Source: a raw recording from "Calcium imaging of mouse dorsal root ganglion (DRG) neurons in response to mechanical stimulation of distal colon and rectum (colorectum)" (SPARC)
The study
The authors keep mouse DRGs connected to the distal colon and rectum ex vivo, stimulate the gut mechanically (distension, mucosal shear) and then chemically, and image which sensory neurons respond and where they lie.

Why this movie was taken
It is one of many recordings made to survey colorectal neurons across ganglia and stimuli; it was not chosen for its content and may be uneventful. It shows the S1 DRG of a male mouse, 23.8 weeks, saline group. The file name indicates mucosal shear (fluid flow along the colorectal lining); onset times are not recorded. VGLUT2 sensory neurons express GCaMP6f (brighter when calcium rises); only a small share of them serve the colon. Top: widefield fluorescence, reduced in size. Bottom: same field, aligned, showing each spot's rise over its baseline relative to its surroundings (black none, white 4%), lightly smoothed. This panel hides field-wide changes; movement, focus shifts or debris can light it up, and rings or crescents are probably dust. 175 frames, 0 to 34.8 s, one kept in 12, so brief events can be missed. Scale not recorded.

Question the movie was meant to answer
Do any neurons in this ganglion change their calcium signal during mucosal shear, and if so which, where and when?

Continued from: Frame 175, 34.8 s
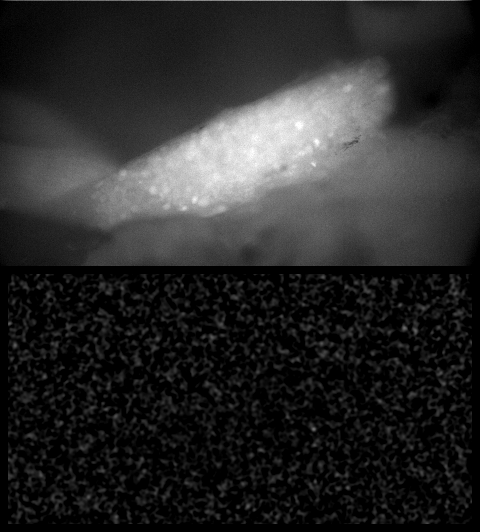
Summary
The S1 ganglion holds sensory somata whose peripheral axons reach their targets, a few of them in the colon. Spikes arriving from the endings open somatic calcium channels and brighten GCaMP6f, which then dims as pumps and buffers lower calcium. Most somata stayed steady throughout. A neuron deep in the blunt end gave small, fast rises of about 2% at 0.8, 2.2, 4.6, 8.2, 10.8 and 18.4 s, and a larger one of over 3% at 14.0 s. Between 7.6 and 8.2 s the whole ganglion was pulled by about a tenth of a soma's width, and it snapped back at 29.4–29.8 s. A neuron on the flank beside the debris began to brighten at 9.0 s and burst repeatedly, peaking near 10.4 s (about 6%), 12.0, 15.2 and 16.2 s, was quiet by 18 s and rose briefly at 26.4 s. A mid-ganglion neuron probably fired weakly several times, most clearly at 13.6, 14.6 and 20.4 s. The streaks at the blunt-end margin, the patches outside the ganglion and a small, sharp object on the flank did not behave like calcium.

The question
Yes, some neurons changed their calcium, but only a few. The clearest is the flank soma beside the debris (9–17.5 s, again at 26.4 s), then the deep blunt-end soma (0.8–18.4 s), then a weaker mid-ganglion soma. Each rises and falls in place as a rounded spot, at its own times, and each brightens at the same spot in at least one other recording of this ganglion, which makes debris or motion an unlikely cause. The flank neuron is the best candidate for a shear response: it was silent for almost 9 s and began about a second after the pull, which probably marks flow starting. The deep neuron was firing before the pull, so its activity looks ongoing. Onset was not recorded, the flank cell also shows small rises before the pull in a second shear recording, and weak, brief or field-wide responses could be missed. Gut input is therefore probable for one neuron and unproven for the others.

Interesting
1. The pull and release, almost 22 s apart, may be a hidden stimulus mark. Another shear recording of this ganglion shows the same pair about 22 s apart, and one from another mouse shows disturbances with similar spacing. I am fairly confident of the movement and moderately confident that it marks flow. Log the pump and film gut and ganglion together.

2. The flank soma also brightens strongly, by roughly 13% and 28%, in two recordings that were probably distension. It is therefore probably a colorectal afferent that answers wall stretch. An earlier survey found no S1 neurons answering both shear and distension [PMC6513768], so flow may have excited this one by slightly stretching the wall. Confidence is moderate. Measure pressure during flow, vary flow and pressure separately, then block spikes with tetrodotoxin plus a NaV1.8 blocker.

3. The deep blunt-end neuron fires at low rate before the pull and falls silent after 18.4 s. Spontaneous firing is likely, but a slow suppression during flow is possible. Confidence in the activity is good and in the cause low. Record several minutes without stimulus and then repeat the flow.

